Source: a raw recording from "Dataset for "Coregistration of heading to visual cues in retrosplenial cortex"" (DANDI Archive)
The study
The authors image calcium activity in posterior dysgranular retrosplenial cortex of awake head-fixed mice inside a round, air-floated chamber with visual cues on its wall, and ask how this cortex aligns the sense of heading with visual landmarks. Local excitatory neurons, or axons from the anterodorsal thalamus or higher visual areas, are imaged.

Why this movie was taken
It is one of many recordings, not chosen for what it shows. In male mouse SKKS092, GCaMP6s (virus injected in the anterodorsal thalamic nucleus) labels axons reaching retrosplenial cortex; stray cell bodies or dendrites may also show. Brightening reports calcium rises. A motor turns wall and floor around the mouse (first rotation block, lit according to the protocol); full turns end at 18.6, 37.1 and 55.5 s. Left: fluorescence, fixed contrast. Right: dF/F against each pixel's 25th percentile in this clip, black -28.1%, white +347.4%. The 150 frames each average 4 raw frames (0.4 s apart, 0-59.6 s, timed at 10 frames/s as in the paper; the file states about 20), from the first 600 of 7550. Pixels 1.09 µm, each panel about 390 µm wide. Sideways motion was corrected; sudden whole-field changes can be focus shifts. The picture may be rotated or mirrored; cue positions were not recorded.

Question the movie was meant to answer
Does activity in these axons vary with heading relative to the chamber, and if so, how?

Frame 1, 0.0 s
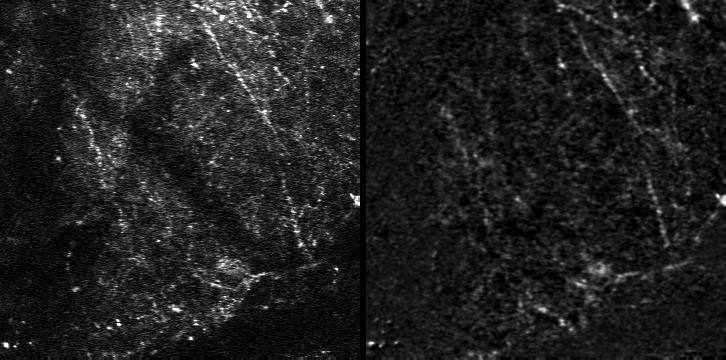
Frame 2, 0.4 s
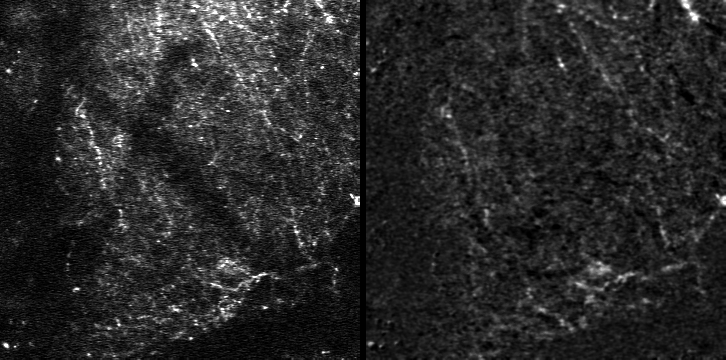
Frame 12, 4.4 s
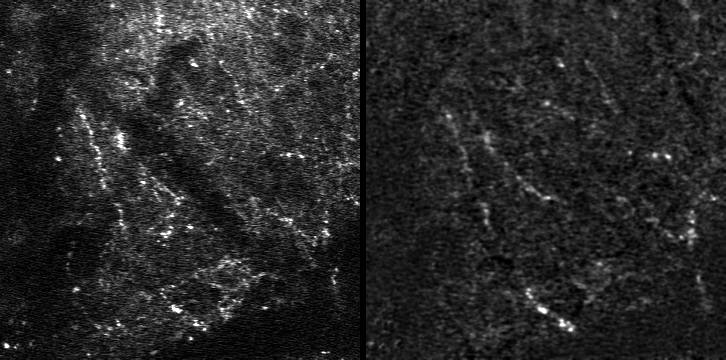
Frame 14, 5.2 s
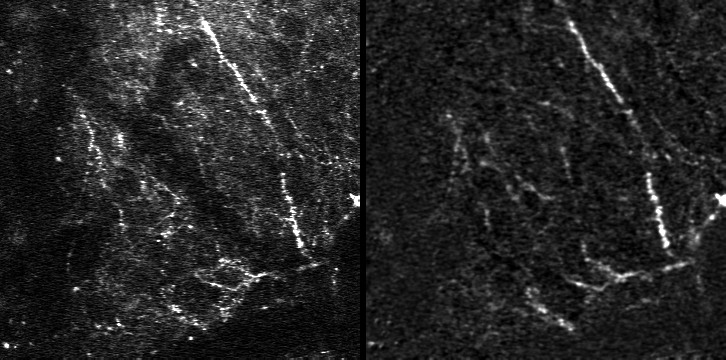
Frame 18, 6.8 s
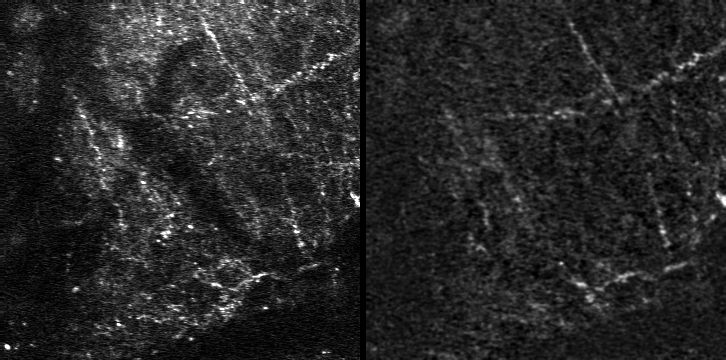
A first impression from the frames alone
A beaded axon, a stray soma and a smooth process repeatedly brighten together regardless of chamber angle. Seen: these parts are raised together at 0.0, 4.8-5.2, 30.4, 34.8 and 38.8 s, at widely different chamber angles, and the body usually outlasts the axon. The axon's lower end stops close to the smooth process without a visible join. Established: retrosplenial cortex projects back to the anterior thalamus, so virus injected there can label cortical neurons retrogradely. Inference: this may be one stray cortical neuron with its own axon, contaminating a thalamic-axon data set, or a thalamic axon driving a labelled cortical neuron, or two cells sharing a drive. The first would change how such fibres should be pooled; the second would be a visible input-output pair.

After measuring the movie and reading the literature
One branching fibre, not an input-output pair
Pieces that flash together in a mouse brain movie look like parts of one branching nerve cell, seen lighting up together in four full events here and one in a second recording of the same mouse, while a separate crossing fibre explains some of the times when the bright spot seems to flash alone.

Cell type, the identity of the bright body and membrane continuity could not be tested: there is no z-stack, histology, uncropped frame or full-rate data. One measurement goes against the simplest reading: the smooth process stays bright while the straight axon is dim during frames 2-11 and 20-25, and decays more slowly in the first of four events.

The joint brightening itself is real. In 4 of 4 axon onsets the process starts on the same or an adjacent 0.4 s frame, as do the neurite and body. Detrended correlations with the upper axon are 0.73-0.95 for arbor parts, above shift nulls of at most 0.45; unsaturated body pixels reach only 0.60, and frame-to-frame differences correlate less (0.33-0.89). Frame similarity is ordinary at onset and correlations persist after field-wide components are removed, though those components explain much of each trace.

Two parts of the first description change. The axon does meet the process: bridging pixels follow the axon at 0.66 here and 0.79 in rec_16005688, a recording of nearly the same field in this mouse, and only 1 of 171 and 1 of 177 displaced masks did as well. The meeting is visible in the second recording, where the same parts light together in its one strong event. A branch and a close overlap look alike in a single plane; shared timing favours a branch. Second, a thin fibre, uncorrelated with the axon (0.06), runs through the bright body and is lit in three moments when the body is high and the axon low. Display saturation also distorts the body's decay.

Could processing have made this? Four-frame averaging hides onset order and any synaptic delay. One optical plane can hide or feign joins, and out-of-plane light can mix crossing fibres, as it does at the body. The crop cuts the body, and the fixed contrast clips it. Averaging, cropping or contrast would not make separate structures rise together in four events and again in another recording.

I conclude that one neuron's arbor is active as a unit (about 85%), most likely a thalamic axon (about 60%), with a stray local neuron possible (about 25%). An input-output pair is unlikely but not excluded.

No heading tuning was detected (p=0.90); four onsets cannot exclude it. The source already drops regions correlated above 0.5 to avoid sampling one axon twice, and grouping segments of one axon is established. What remains is a modest local caution: this arbor should count once, and a region on the body mixes two fibres.

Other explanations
(1) One stray local neuron, soma at the edge with its own neurites: about 25% (included in the 85% for one neuron). For: compact body of 77-111 px (about 90-130 µm2), cut by the crop; smooth parts; slower decay in the process in one event; projections from this cortex back to the nucleus. Against: at the site rec_16005688 shows a fibre with a small swelling and no clear soma, depth offset unknown. 
(2) Thalamic axon driving a separate labelled cortical cell: about 5%. For: process outlasts axon in two spells. Against: bridge in 2 of 2 recordings. A synaptic delay cannot be resolved at 0.4 s, so timing is no test. 
(3) Two or more cells sharing a drive: about 7%. For: the two process-only spells; against: bridge and repeat. 
(4) Focus shift or motion as main cause of the joint events: about 3%. Against: similarity to the previous frame is ordinary at onset (0.76-0.82, median 0.78), correlations survive regression, and the crossing fibre is independent. Focus probably does shape the slow process trace. 
(5) Body outlasting axon is from crossing fibre plus saturation: supported in part, not mutually exclusive with the above.

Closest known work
Nearest opened: PMC12121936 (matching passages): segments of one cell appear as separate correlated regions and are overcounted unless grouped. Same phenomenon; differs in area (hippocampal CA1) and in giving a method. PMC8572142 (matching passages): thalamocortical boutons grouped by correlation into single axons, arbors about 770-790 µm across; visual cortex. PMC10082791 (source): same data, duplicate rule, no description of this arbor. PMC8233040 and PMC10932540 (abstracts only): anterior thalamic input to retrosplenial circuits and synchronous heading coding; no imaged arbor. Left as new: only this individual arbor, with its crossing fibre at the bright body; no new principle.

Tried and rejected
Focus as main cause of the joint events: field similarity and six-component regression, rejected, though the slow process trace may carry focus. Body as an independently active cell: two-source regression shows a crossing fibre in three body-high, axon-low moments (frames 20, 35, 61). Chance correlation at the join: displaced masks, 1 of 171 and 1 of 177 as high. Identical decay of axon and process: failed in the first event and in frames 2-11 and 20-25. Heading tuning: p=0.90, underpowered. Onset order: not resolvable. Unsaturated body pixels: r=0.60 but mixed with the crossing fibre. A check failed on a software argument; rerun found a 1.5 and 3 px shift between rec_16005687 and rec_16005688. Searches on retrograde contamination found nothing directly relevant.

